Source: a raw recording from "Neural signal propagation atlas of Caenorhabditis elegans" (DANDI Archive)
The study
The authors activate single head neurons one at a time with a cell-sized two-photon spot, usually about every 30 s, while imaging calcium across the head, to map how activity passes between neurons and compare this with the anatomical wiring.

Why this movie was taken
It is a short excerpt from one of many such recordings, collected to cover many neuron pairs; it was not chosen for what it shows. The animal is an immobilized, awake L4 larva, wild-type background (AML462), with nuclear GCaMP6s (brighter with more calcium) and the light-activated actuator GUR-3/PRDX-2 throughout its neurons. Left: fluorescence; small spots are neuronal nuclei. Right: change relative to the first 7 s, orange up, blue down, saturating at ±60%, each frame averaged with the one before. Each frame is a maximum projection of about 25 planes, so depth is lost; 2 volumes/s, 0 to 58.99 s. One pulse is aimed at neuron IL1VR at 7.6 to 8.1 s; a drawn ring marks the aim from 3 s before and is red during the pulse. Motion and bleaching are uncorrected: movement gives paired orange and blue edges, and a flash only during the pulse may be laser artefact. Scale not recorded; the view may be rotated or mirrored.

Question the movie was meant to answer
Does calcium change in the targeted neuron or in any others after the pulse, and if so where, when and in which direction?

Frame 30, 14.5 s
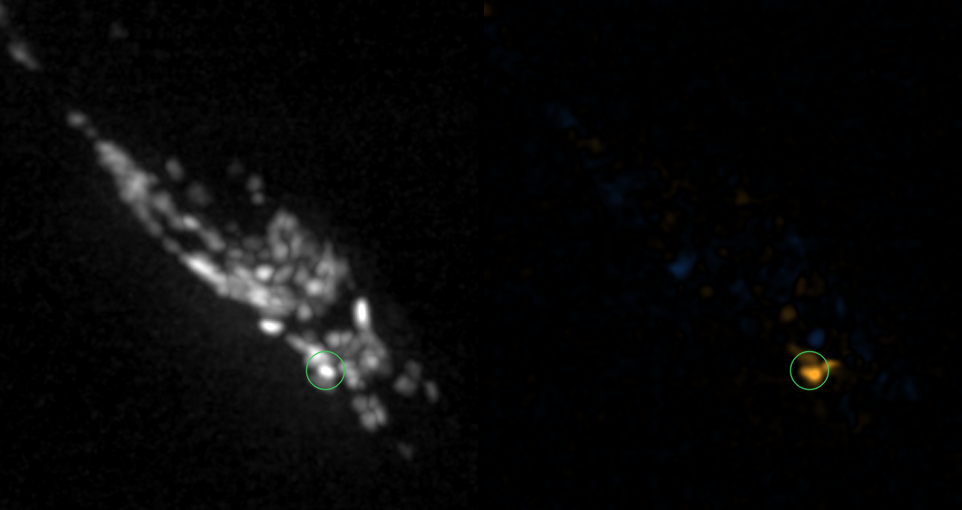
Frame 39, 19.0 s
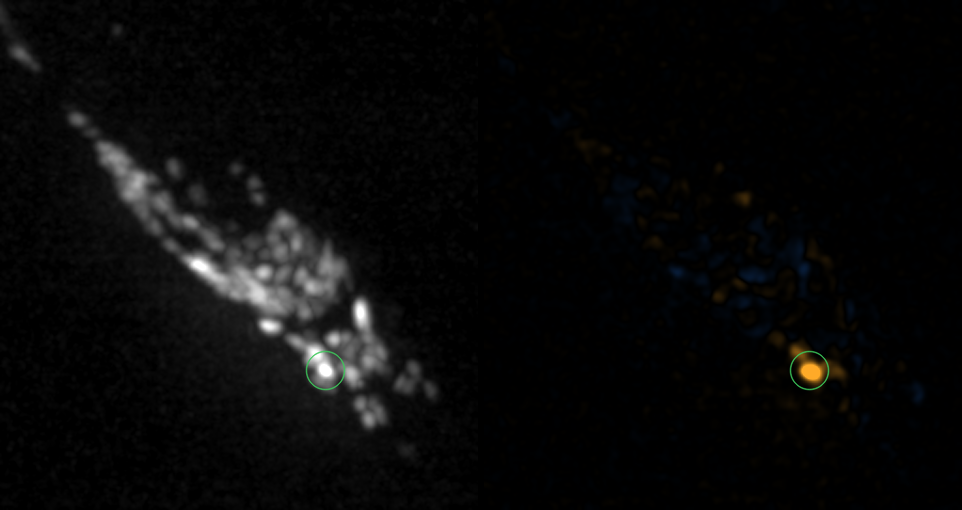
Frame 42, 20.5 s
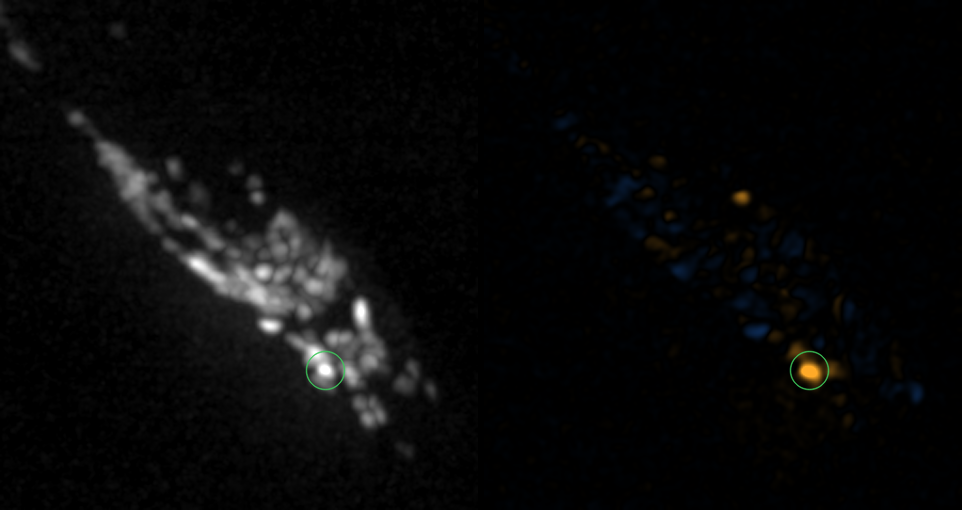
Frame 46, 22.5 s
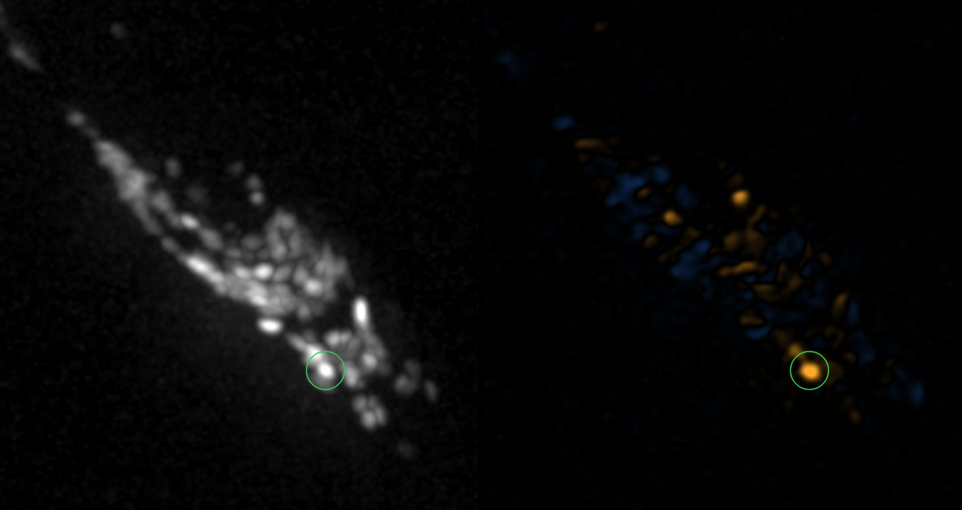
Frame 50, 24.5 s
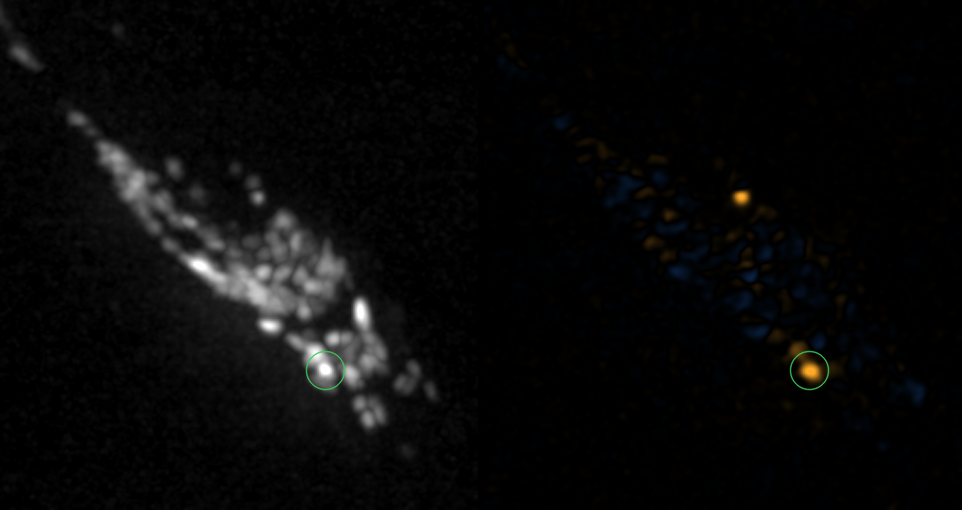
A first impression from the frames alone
A distant single neuron starts rising as IL1VR's rise steepens, then climbs in steps. Seen: this nucleus is near baseline at 13 s, weakly raised at 14.5 s, clearer at 18.5 s, about doubled by 20.5 s and higher again by 24.5 s. It stays a filled spot without a matching dim edge, and the nearby dim nuclei do not follow. Its onset comes about 6 s after the pulse and 1-2 s after IL1VR's own steep phase begins at about 12.5 s. Inference: it may follow IL1VR's calcium rather than the light, through slow, peptidergic or multi-step signalling. Spontaneous activity fits one trial equally well. Few other nuclei rise convincingly, so any propagation would be very selective.

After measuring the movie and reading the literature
Distant neuron brightens slowly; cause cannot be told
After a light pulse aimed at one head neuron of a worm, one small distant nerve-cell nucleus brightened to about three times its starting level over 40 seconds and stayed bright, but a single trial cannot show whether the pulse caused this or the cell became active by itself.

First, what is missing: the movie holds one IL1VR pulse, in one worm, with 7 s of baseline. Repeats, sham times, the cell's name and mutants are not available, so cause is untested.

What is seen is solid. A small dim nucleus, distant from IL1VR, reaches 0.24 above baseline at 14.4-16.4 s, 0.87 at 20.4-22.4 s, about 1.2 by 24 s and 1.94 at the end. Its fitted width and centre stay constant as its amplitude triples, and it never clips. Its neighbour falls by 5 counts, too little to account for a gain of 48. Its largest 3-s step is 0.74; the other 46 nuclei outside the target area never exceed 0.25. Maximum projection could merge two cells stacked in depth, but would not create a rise; frame averaging was avoided by measuring the left panel.

Timing is softer. IL1VR begins to climb at 8.5-10.75 s and is steepest at 12.5 s. The second cell's onset fits at 8, 13.5 or 14.25 s; in 2 of 3 windows it follows IL1VR's start by 2.5-7 s, in the third the order is open. The first reader's order is thus likely, the exact delay not secure. 'Steps' and ramps fit the early climb about equally.

The first reader stopped at frame 50. At 44.5-47.5 s the cell rises again by 0.68, nearly as much as the first time, when IL1VR has been at baseline since 40.5 s and no pulse is recorded. It therefore does not simply follow IL1VR. Either something switched it into a lasting state, or it is active by itself.

The background rate cuts both ways. Before any pulse 4 of 279 nuclei in four movies rise by more than 0.4, but 0 of 49 in this worm (automatic, largely unchecked). One nucleus of 84 in worm 67 brightens 17-22 s after an RMDVR pulse, possibly a late network effect; another rises soon after that pulse and stays high, so lasting rises are not peculiar to IL1VR. Of 10 by-eye counterparts in four worms, none rose comparably.

The nearest paper, the source (PMC10632145, passages read), reports variable responses and warns that activity seen in isolation can easily be classed as a response; it tests pairs against unstimulated recordings. I found no text on IL1; figures were not viewable.

Inference: independent activity about 55%; IL1VR-dependent in any form about 30%, mostly a triggered lasting state; imaging light or earlier pulses 12%; artefact 3%. The event is real, ordinary in kind and uninterpretable from this single trial.

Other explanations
1. IL1VR (or the pulse) switched this cell into a lasting high-calcium state by a slow, multi-step or extrasynaptic route: about 20%. For: order, selectivity, persistence; in worm 67 one nucleus (154,378) rose at about 10-15 s after a 7.3 s pulse and stayed at 1.55 at 58 s, so a delayed lasting rise after a pulse is seen elsewhere. Against: one trial; the separate step at 45-47 s needs a further cause. Route untested.
2. The cell simply follows IL1VR's calcium: about 10%. Against: it does not decay with IL1VR and rises again when IL1VR is at baseline. For: 0-30 s fit; an almost lossless integrator fits the whole clip with R2 about 0.85 but would flatten by 40 s.
3. Slow effect of imaging light, earlier pulses or immobilization: about 12%. The clip is near the recording's end (planes 57567-60534 of 62531). Not testable here.
4. Motion, focus, projection or overlap artefact: about 3%. Width and centre constant, neighbour drops only 5 counts. Depth is lost, so a second cell directly above or below at the same x,y cannot be excluded; that would change which cell rose, not that one rose.

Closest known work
PMC10632145 (opened, passages; nearest): same preparation. Same: calcium rises in distant neurons after single-neuron stimulation, variability between trials, and an explicit warning about isolated events. Differs: pairs are judged over all observations of that pair against a no-stimulation null, on about 30 s timescales. Left as new: only this one event, in an unnamed cell, lasting beyond 50 s after the pulse.
PMC11228852 (opened, passages): the TWISP strain; GUR-3/PRDX-2 chosen to avoid optical crosstalk, which weakens but does not exclude an imaging-light effect. No such rise found in the passages read.
PMC9521893 (abstract only): I2 pharyngeal neurons sense H2O2 through GUR-3/PRDX-2; a lead only.
PMC5120884 (abstract only): peptidergic RID sustains the forward motor state; precedent for slow modulation, different cell and stimulus.

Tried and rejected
Local recentring against fixed aperture: same trace. Apertures of 3-6 px: baseline SD 0.08-0.10 in all. Kernel fitting from IL1VR: flexible and cannot decide cause from one trial. A firm spontaneous rate from other movies: not claimed; rec_16073200 and rec_16073444 move too much, rec_16073162 drifts and gave artefact values (for example 33 at 69,265), and the detector's counts in rec_16073328 and rec_16073400 (28 and 23 events) mix evoked rises, motion and edge artefacts (14,285). Rises soon after pulses in those movies follow other targets. My first view that IL1VR's 12.5 s steep phase was wrong was withdrawn after a check. Naming the cell from position, for instance as a posterior pharyngeal neuron, was rejected as guesswork: depth and colour are lost.
Data handling: maximum projection can hide a second cell at the same x,y; the two-frame averaging affects only the right panel and cannot produce a 40 s rise (I measured the left panel); the one-minute excerpt leaves 7 s of baseline, and is the main reason cause cannot be judged.

